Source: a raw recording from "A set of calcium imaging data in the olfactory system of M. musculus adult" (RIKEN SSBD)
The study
In vivo two-photon GCaMP imaging of the adult mouse olfactory system, from sensory neurons to mitral/tufted cells. The collection compares activity during nasal airflow (natural breathing, artificial sniffing or continuous flow) and during odors at several dilutions.

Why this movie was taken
It is one trial of a series using benzaldehyde or valeraldehyde at 1:100 with periodic or continuous airflow. This one is benzaldehyde 1:100 with periodic airflow, one artificial sniff per 0.6 s (inferred from file labels and the series' signals). The target is mitral/tufted cells, probably their dendrites in glomeruli (inferred); GCaMP variant and genotype are not recorded. Both panels show the same 509 x 24 µm strip, 0.66 µm per pixel. Top: fluorescence in gray, fixed contrast, lightly smoothed. Bottom: change from the 47-52 s mean: black none, red +30%, yellow +80%, white +150% or more, blue -25%, cyan -50%; blurred by 4 µm, detector offset not subtracted. There are 207 frames, 0.106 s apart, each the mean of 3 scans, covering 47.0-68.8 s of a 76 s recording. Stimulus times were not recorded; odor onset near 54 s is inferred from other signals. There is no motion or bleaching correction, so slow drifts or shifts may not be neural.

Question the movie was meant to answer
Does fluorescence in this strip change around odor delivery under pulsed airflow, and if so where, in which direction and with what timing?

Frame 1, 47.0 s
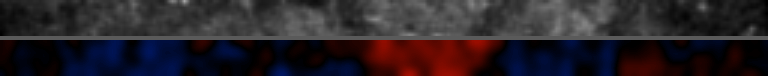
Mitral and tufted cells carry the olfactory bulb's output, and this strip probably crosses their apical dendritic tufts in a row of glomeruli. In each glomerulus, the axons of sensory neurons expressing the same odorant receptor release glutamate onto the tufts, while periglomerular and short-axon cells shape the response with local and lateral inhibition. Depolarisation lets calcium into the dendrites, and GCaMP brightens, lagging and smoothing the electrical activity. Other work shows that airflow alone excites the sensory axons of about half of all glomeruli [PMC13116878], so each artificial sniff, here every 0.6 s, can drive some glomeruli without odor. The trial asks how benzaldehyde changes that airflow-paced activity.

Odor is probably still about 7 s away, yet the tissue is not uniformly at rest. One central domain about 80 µm wide, the size of a mouse glomerulus, sits on average about 13% above its own 47-52 s mean, locally near 20%, while tissue on both sides lies slightly below its mean. A fairly sharp border suggests dendrites sharing one glomerular input and rising together, perhaps caught on a sniff-driven or spontaneous calcium peak. The flanking dip could be inhibition or simply the trough of their own fluctuations; one frame cannot separate these, nor exclude a small tissue shift.

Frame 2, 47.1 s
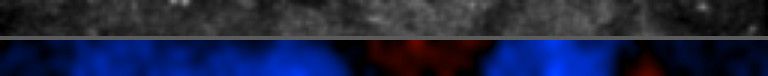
Calcium in the dendrites falls across most of the strip within about 0.1 s. The central domain drops from about 13% above its mean to about 4%, while the tissue on both sides sinks from slightly below its mean to about 12-17% below, locally 25%. This is probably the falling phase of a sniff cycle: between air pulses, sensory neurons release less glutamate, the tufts repolarise, and pumps and buffers clear calcium from GCaMP. A loss of about a tenth in one frame is plausible for a fast GCaMP, but a brief focus shift could also dim everything together.

The central domain stays above its neighbours, so its dendrites may simply be at a later phase of the cycle. The flank beside it now stands out as a sharply bordered patch, also about 85 µm wide, probably another glomerulus. Because centre and flanks fall together, the earlier suggestion that central activity inhibits the flanks is weakened, though delayed inhibition remains possible.

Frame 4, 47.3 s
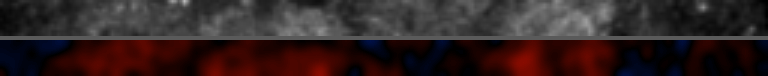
The next sniff-locked calcium rise has probably begun in the glomeruli on both sides of the central domain. Their tufts climb from about 15% below their mean to 7-9% above it, almost all in the last 0.1 s. Such a fast, simultaneous rise fits a synchronous volley from sensory neurons depolarising many dendrites and opening calcium channels.

The central domain does not join in: it declines to about its mean and stays there. That opposite timing, with small bright landmarks holding their positions, makes the focus shift raised earlier less likely. The center is probably late in its cycle, through slower input or local inhibition, or is following activity of its own; other work shows that mitral cells of different glomeruli prefer different phases of airflow.

The flanks are not identical either: the far part of one begins recovering, from about 12% to 5% below its mean, while its inner part, next to the center, is still sinking. If the center follows sniff timing, it should rise again near 47.6 s.

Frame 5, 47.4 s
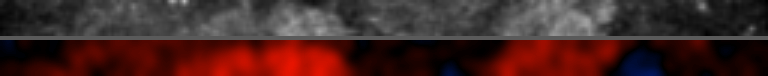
Calcium keeps building in the tufts on both sides of the central domain, as sensory volleys from one air pulse continue to load the dendrites. The inner part of one flank rises from about 8% to 20% above its mean, strongest in the roughly 60 µm next to the center; the other flank rises from about 9% to 15%. Both are climbing together, so the difference between them is one of strength rather than timing. The stronger flank probably receives more airflow-sensitive input or less local inhibition. GCaMP lag could also carry the rise past the peak of firing.

The central dendrites stay within about 2% of their mean, separated from the climbing flank by a sharp border. This supports separate glomerular inputs and argues against a general brightness or focus change. The predicted central rise near 47.6 s remains untested. A small dip just outside the other flank is too weak to call inhibition.

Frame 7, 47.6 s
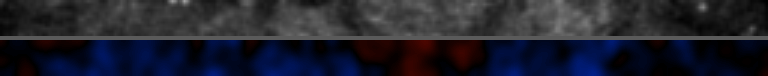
The dendritic tufts on both sides of the center have passed their calcium peak and are now in the falling phase of the cycle. The more active flank drops from about 20% above its mean to roughly 10%, then to about 4% below it; the other falls from near 15% to about 6% below. Sensory input has probably waned between air pulses, letting pumps and buffers clear dendritic calcium, perhaps helped by periglomerular inhibition. Dipping below the mean need not mean inhibition, since that mean averages peaks and troughs.

The central tufts stay nearly level, at only about 3% above their mean. That is within flicker, so the predicted rise near 47.6 s is not clearly seen, and the high center at 47.0 s may have been an occasional burst rather than one phase of a regular rhythm. A steady center between falling flanks still argues against a focus shift.

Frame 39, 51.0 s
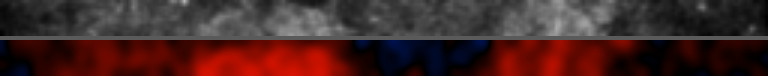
The flanking glomeruli are still following the air pulses, with no visible sign of an odor response. In the latest cycle their tufts go from about 15-20% above their mean to a similar depth below it and back in about 0.6 s, matching the sniff interval. Calcium falls over 0.3-0.4 s but recovers mostly within 0.1 s, as expected if a synchronous sensory volley loads the dendrites quickly and slower clearance plus GCaMP decay empty them. In companion trials with continuous airflow this rhythm is absent, which supports the air pulses as its source.

The central glomerulus is coupled to the pulses only weakly and irregularly. It reaches about 11% near 50.6 s, some 0.2 s after the flanks, following peaks near 49.3 and 49.9 s, but between 47.6 and 49.2 s it never rose more than about 6% above its mean. Averaged over cycles its pulse component is only a few percent and about 0.1 s late. Similar irregular fluctuations persist there under continuous airflow, so much of its activity is probably not sniff-driven. Its latest fall begins while the flanks are still low, so flank activity is unlikely to start that fall. These two behaviours are the baseline against which benzaldehyde must be judged.

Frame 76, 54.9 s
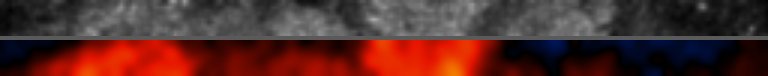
Two glomeruli are probably starting to respond to benzaldehyde. Within one frame, calcium in the central tufts jumps from near their mean to about 35% above it, locally near 50%. An outer domain, roughly 80 µm wide and separated from the center by the inner flank, rises from about 8% below its mean to nearly 30% above. It splits sharply from that flank and is probably its own glomerulus. Sensory neurons whose receptors bind the odor probably add glutamate to the airflow-driven input.

Until now the flanks have kept their baseline rhythm, and the last rise, near 54.5 s, peaked at the usual 15-20%. This rise comes only about 0.4 s later, ahead of the next expected flank rise. The other flank has only regained its mean and the inner flank reaches 11-14%, so the first drive is uneven, arguing against a focus change.

Both jumps go well past anything earlier in the movie, since neither the center nor the outer domain had exceeded about 13%. The start comes about 1 s after the inferred onset, and companion benzaldehyde trials jump within about 0.1 s of this time although their air pulses differ in phase, which points to odor delivery rather than a chance sniff peak.

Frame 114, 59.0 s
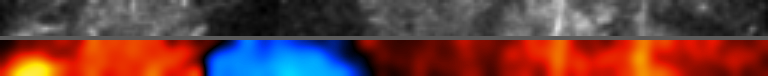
Benzaldehyde has probably reorganised the glomerular map, exciting some mitral/tufted tufts and silencing others. One frame after the first jump, calcium stood about 75-95% above mean in the outer domain, center and other flank together, and it has pulsed every 0.6 s since. The outer domain holds its peaks at 100-110%, while the center's decline from about 90% to 57% and the other flank's from about 110% to 72%, probably through sensory adaptation or growing inhibition. All three now peak together within 0.05 s. Thin processes, probably dendrites, lit up in and beyond the other flank; the farther one peaks about 0.1 s later. The current frame catches the excited tufts falling between pulses.

The inner flank, about 100 µm wide, took the opposite course. It reached only its usual 15% on the first odor pulse, then fell to about 17% below its mean within half a second, deeper than 25% by 56 s and now about 33%, with its core near 40% below. A ripple of only a few percent remains of its sniff rhythm. In companion trials with continuous airflow it brightened by over 50% before falling, so it probably receives odor-driven input that then fails or is overridden. Lateral inhibition or depolarisation block of its axons could do this; in other work, suppressed mitral/tufted calcium nearly always came with reduced glutamate input [PMC8059884]. Its neighbours brighten across sharp borders, so a focus change is unlikely.

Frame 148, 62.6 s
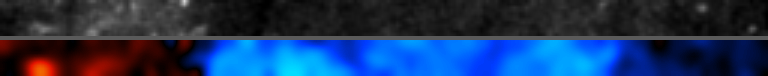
Excitation has ended almost everywhere at once, leaving the outer glomerulus as the only strongly pulsing one. The last shared pulse peaked near 60.6 s, at about 37% in the center, 51% in the other flank and 104% in the outer domain. The next, due near 61.2 s, is missing: the center and other flank fell through their mean near 60.9-61.0 s and sank to 30-35% below it by 61.6 s, joining the still-suppressed inner flank, and the thin processes faded with them. A common stop after ten pulses, about six seconds from the start, probably marks odor offset; companion benzaldehyde trials stop at nearly the same time.

The outer tufts also dipped to about 9% below their mean, then resumed near 61.4 s with successive peaks of about 95% and 77%, each reached within 0.2 s and followed by a fall over 0.3-0.4 s. Under continuous airflow they show no such pulses after the stop, so air pulses probably drive them, through axons left more excitable or with residual odor bound. A small spot beyond them keeps pulsing and stays 25-35% up even in the troughs, suggesting calcium that does not fully clear in one cell or process.

The center shows no sniff rhythm and the other flank at most a faint rise. Sensory adaptation, afterhyperpolarisation or lateral inhibition could silence them. The sharp borders and stable landmarks argue against defocus.

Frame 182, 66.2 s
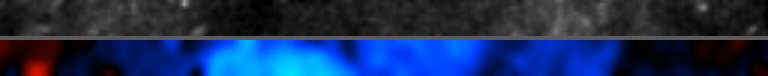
The bulb is recovering unevenly from the probable odor period. The outer tufts lose their extra drive pulse by pulse: peaks fall from about 60% above their mean at 62.7 s to 37% near 64 s, 19% at 65.1 s and 5% at 65.7 s, with troughs now about 14% below. A steady decay over several seconds fits fading of the sensory axons' heightened response, or residual odor unbinding, while the air pulses continue.

The other flank regained airflow drive first. Its pulses reappeared near 62.8 s and by 64 s climbed from about 25% below its mean almost to it within 0.2 s, then sank over 0.3 s. A thin process there, probably a dendrite, peaks slightly higher, about 5% above. The center began to pulse only from about 64 s and is still at 20-30% below, while the inner flank stays flat at 35-45% below.

Suppression outlasting the outer response makes inhibition driven by that glomerulus alone less likely. Lasting hyperpolarisation, depressed sensory release or inhibition from unseen glomeruli could sustain it. The persistent spot now dips to about 10-15% above its mean, so its calcium does clear.

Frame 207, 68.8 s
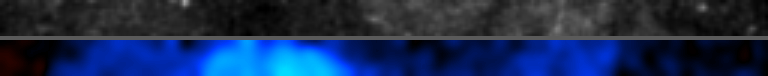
Airflow drive is returning to the center, while the glomerulus that benzaldehyde excited most is falling quiet. The center's tufts, 25-30% below their mean at 66.2 s, now fall to about 20% below near 68.4 s, then climb over roughly 0.3 s to almost their mean. The other flank follows a weaker rhythm, 20% to 10% below. This climb is slower than the baseline jumps, perhaps because fewer sensory axons fire together or inhibition still opposes them. The two peak together, so the center's late phase is not evidently restored.

The outer tufts barely pulse now, staying about 15% below their mean, which suggests sensory adaptation or depressed glutamate release after strong drive. The persistent spot has sunk to within about 10% of its mean, so its calcium has largely cleared.

The inner flank remains flat, 35-45% below its mean. Such uneven recovery fits glomerulus-specific inhibition or input loss better than defocus, but the movie ends before it recovers, so the cause stays open.

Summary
Sensory axons release glutamate onto mitral/tufted tufts within glomeruli, where local inhibition shapes the resulting calcium signal. From 47 to about 54.8 s, the flanks followed the 0.6 s air pulses, rising quickly to 15-20% above their mean and falling over 0.3-0.4 s, while the central glomerulus fluctuated weakly and irregularly, with only a small, slightly late pulse component. Near 54.9 s the center and an outer domain jumped together, the other flank followed 0.1 s later, and all three then pulsed in step, probably as benzaldehyde added receptor-specific drive.

The outer domain held peaks of 100-110%, while the center declined from about 90% to 37% and the other flank from 110% to 51%. The inner flank gave one weak rise, then fell within half a second and stayed suppressed, losing nearly all its rhythm. After ten pulses, at about 61 s, excitation stopped everywhere at once, probably at odor offset; the kymograph through the bright spot shows the same start and step. The center and other flank sank 30-35% below their mean. The outer tufts resumed pulsing near 61.4 s and faded over about 5 s. The other flank regained its rhythm from 62.8 s and the center from about 64 s; by 68.8 s the center had largely recovered, and the inner flank had not.

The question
Yes: fluorescence changes in both directions, by location. The outer domain is excited from 54.9 s into the mid-60s; the center and other flank are excited from 54.9-55.1 s to 61 s, then suppressed; the inner flank is suppressed from about 55.4 s to the end. Compare 51.0, 55.0, 56.3, 61.3 and 68.8 s, with the kymograph for timing. Odor times were not recorded and no odor-free trial was compared. Still, a repeat benzaldehyde trial shows the same map and timing, continuous airflow abolishes the flanks' baseline rhythm but not the benzaldehyde responses, and valeraldehyde gives a different map with little central response. Benzaldehyde is therefore the likely cause. Stable landmarks, a reference dot that kept its brightness and opposite, sharply bordered changes argue against defocus or bleaching. Percentages are probably underestimates because detector offset was not subtracted.

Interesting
1. The outer glomerulus kept pulsing for about 5 s after the general stop, first far above its airflow baseline. In continuous-airflow trials it did not, so air pulses probably drive it, perhaps through sensory axons left more excitable or with odor still bound. Confidence is good for the dependence on pulsed air, low for the mechanism. Imaging its sensory axons after odor, with air pulses withheld or resumed, would test it.

2. The inner flank lost its airflow rhythm between excited neighbours and remained suppressed after they quietened. Under continuous airflow it was clearly excited first, and its suppression lasted until about 68 s. This could mean fast failure or block of its sensory input, or lasting lateral inhibition; in other work, suppressed mitral/tufted calcium nearly always came with reduced glutamate input [PMC8059884]. I am confident of the suppression, not of its cause. Imaging sensory axons and mitral/tufted tufts together, while blocking GABA receptors, would separate these.

3. After the step near 61 s, the small spot kept pulsing and declined over about 6 s, while tissue just beside it dropped sooner. It pulses with the outer tufts but clears less between pulses, so one cell or process of that glomerulus may clear calcium slowly or keep receiving input. Confidence is moderate for the decay and low for its identity. Sparse labelling with a faster indicator, plus voltage imaging, would tell clearance from firing.

